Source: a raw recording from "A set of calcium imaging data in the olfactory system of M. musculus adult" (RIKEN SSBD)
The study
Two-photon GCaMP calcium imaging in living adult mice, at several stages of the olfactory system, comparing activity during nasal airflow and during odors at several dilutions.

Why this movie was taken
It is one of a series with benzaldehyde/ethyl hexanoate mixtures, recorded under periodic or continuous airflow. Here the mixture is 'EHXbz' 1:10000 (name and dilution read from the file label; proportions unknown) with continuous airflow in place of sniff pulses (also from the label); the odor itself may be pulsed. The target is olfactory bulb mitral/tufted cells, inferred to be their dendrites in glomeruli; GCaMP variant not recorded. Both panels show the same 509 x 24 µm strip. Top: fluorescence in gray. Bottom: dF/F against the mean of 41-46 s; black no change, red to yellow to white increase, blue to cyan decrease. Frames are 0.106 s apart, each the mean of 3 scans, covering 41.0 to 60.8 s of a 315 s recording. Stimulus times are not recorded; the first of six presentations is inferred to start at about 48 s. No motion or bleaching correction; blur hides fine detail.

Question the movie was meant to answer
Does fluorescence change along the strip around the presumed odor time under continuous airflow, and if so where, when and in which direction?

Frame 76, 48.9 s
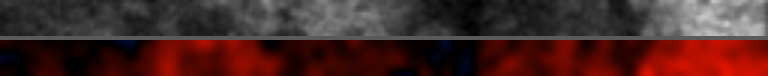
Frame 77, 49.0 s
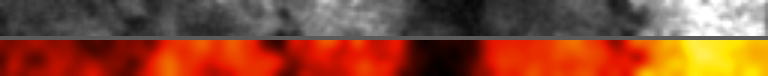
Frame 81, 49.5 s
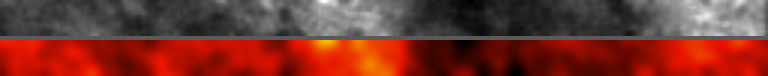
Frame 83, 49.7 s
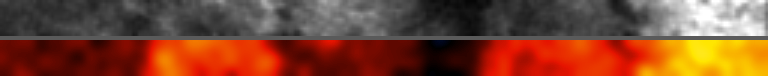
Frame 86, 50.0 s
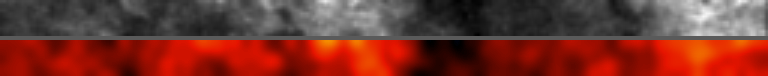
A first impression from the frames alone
Early and late territories alternate along the strip, and their order repeats in both volleys. At 48.9 and 49.7 s the early regions are strongly active while the mid-strip neuropil between them is weak; at 49.5, 50.0 and 50.1 s mid-strip is relatively stronger. Because an early region lies on each side of a late one, a wave spreading along the tissue, scan timing or a uniform movement cannot produce the order. Glomerulus-specific onset latency is established elsewhere; here the inference is that benzaldehyde and ethyl hexanoate, or receptor affinities, divide neighbouring glomeruli into at least two timing groups. The lag is only one to two frames.

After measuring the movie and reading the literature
Neighbouring smell-map patches respond in fixed time order
In one strip of a mouse's olfactory bulb, two patches rise about 0.05 to 0.1 second later than three patches around them when an odor mixture arrives, in all three recordings examined, and the two late patches also respond much more weakly to the second odor burst.

Mitral and tufted cells gather input in glomeruli, each fed by one receptor type. The first reader saw early and late stretches alternating along a strip of mouse olfactory bulb, in the same order in two successive volleys. That is real. What is missing comes first: no single-odor movies, no 28 Hz scans and no further presentations were available, so the cause cannot be settled.

I decoded the dF/F colours and split the strip into two late zones (L1 at the left end, L2 mid-strip) and three early ones (E1 between them, E2 and E3 beyond the gap). In the main movie the late zones reach half of their first peak 71-97 ms after the early ones. Over three movies of the same strip the order holds in 18 of 18 zone pairs, and in 15 of 15 measurable pairs for the second volley. A shared waveform with real noise never reproduced it (largest null 17 ms, smallest observed 51 ms). L1 and E1 have equal peaks but differ by 97 ms. The gray panel agrees. Sideways motion is negligible. Averaging, blur and colour act alike on every column and cannot make the order, though averaging hides the exact onset.

The late zones carry two more marks in 3 of 3 movies: their second response falls to 0.41-0.61 of the first, against 0.82-0.99 in early zones, and they lack the clear post-odor dip.

Several measurements limit the reading. The lag grows from 20% to 80% of the rise in all 18 pairs, so a slower rise is part of it, and low-pass fits do as well as or better than a delay. No simple linear model fits both volleys. Before odor, the air rhythm in two periodic movies puts late zones near E3 but 42-83 ms behind E2, so inherited airflow timing is only partly disfavoured. The main movie is labelled continuous airflow, yet its volleys are about 0.64 s apart, for a reason not recorded.

That benzaldehyde and ethyl hexanoate divide the zones is untested. Receptor affinity, slower kinetics and inhibition of late zones by early ones all remain open, and the zones are glomeruli only by inference.

Glomerulus-specific latency, rise and adaptation in these cells are documented (nearest: PMC8059884; also PMC6397951), and suppression of later channels by earlier ones has been proposed (PMC12236928). The likely source paper could not be read. I call this a clean, repeated new case of a known kind in one field. What is left to follow is the joint pattern in two zones: late, attenuating and without a dip.

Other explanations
1. Scan timing, uniform sideways movement, travelling wave: excluded in practice. Late zones have early zones on one or both sides; sideways SD is <=0.06 px and vertical 0 at the measured resolution; a full strip takes about 35 ms (inference). Depth motion was not measured, but would have to repeat zone by zone in 3 of 3 movies. <3%.

2. Response size or noise: rejected by equal-sized E1 and L1 and by the joint null. A pure threshold model fails (rms 0.18-0.26). <3%.

3. Slower kinetics without true delay (calcium handling, indicator level, cell type, sustained input): not excluded, about 45% as the larger part of the lag. Lag grows from 20% to 80% of the rise in 18 of 18 pairs, and in first-volley fits low-pass equals or beats delay in 6 of 6 late-zone fits. The lag at 20% (26-93 ms) can come from either.

4. Timing inherited from airflow: partly open, about 15%. In the two periodic movies the pre-odor air rhythm puts L1 and L2 within -34 to +7 ms of E3, which does not predict their odor lag of 51-100 ms. But measurements against me: relative to E2 the late zones do lag in air by 42-83 ms, and L1 lags E1 by 18-39 ms. The gap carries a 5% rhythm too, so this rhythm may include out-of-focus signal or movement.

5. Early zones inhibiting late ones: no test here; about 30% as a contributor.

6. Two components, or different delivery times: untested, about 25%.

These causes can co-exist.

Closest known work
Nearest: PMC8059884 (opened): glutamate onto mitral/tufted tufts; glomeruli driven by one odorant differ in onset latency, rise and duration, consistently over inhalations, and some adapt across inhalations; calcium follows. Nearly the whole finding. Left as new: this mixture, this arrangement, and late rise, attenuation and missing dip occurring together in two zones; passages read did not link lateness to adaptation, but I did not read the whole paper.

PMC6397951 (opened): onset latency set by glomerulus, about 150 ms total spread, tens of ms within one. Differs: interneurons, single aldehydes.

PMC12236928 (opened, a check, preprint): output cells of later glomeruli suppressed by earlier ones, also with benzaldehyde mixtures. Closest mechanism for late plus attenuated; differs in identified cells and optogenetics.

PMC6597857 (opened): diverse latencies in output cells and sensory input under artificial inhalation.

PMC8578712 (opened): transmitter input dynamics set most timing; adaptation partly multisynaptic.

PMC7335155 (opened): mixture antagonism, no timing result found. PMC3610170 and PMC6768483, opened: no matching result in passages read. PMC6674558 (Spors 2006) not open.

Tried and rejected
Pure scaling and pure threshold of the early traces fail (rms 0.18-0.26), and no simple linear model fits both volleys. Second-volley half-rise is biased by the decaying first response, so steepest rise was used as a check; it agrees in the main movie (173-195 ms), but in file 12 the late slopes are small (about 3% per frame) and in file 10 L1 has no second rise, so its computed 277-282 ms was discarded. Pre-odor phase in the main movie is unusable: there is no strong air rhythm (E3 0.75% at 1.67 Hz against 15-16%).

Withdrawn from my first version: that a slow indicator is contradicted by late zones keeping pace in air, and that odor order is independent of airflow order. Both compared with E3 only; against E2 the late zones lag in air by 42-83 ms.

Gap latency is too weak to interpret. In file 10 E3 averages 148%, at the colour limit, so its peak is a lower bound.

Processing: averaging three scans, the 4 um blur and the colour map act equally on all columns, so they can smear but not create a zone-specific order; averaging does hide the true onset. The 20 s excerpt shows one presentation of six, and the choice of 41-46 s as baseline cannot affect relative timing. Without bleaching correction the dip size is uncertain: early zones stay below baseline at the end of the excerpt (-1.7 to -7.7%), but late zones also drift by -0.3 to -2.0%.

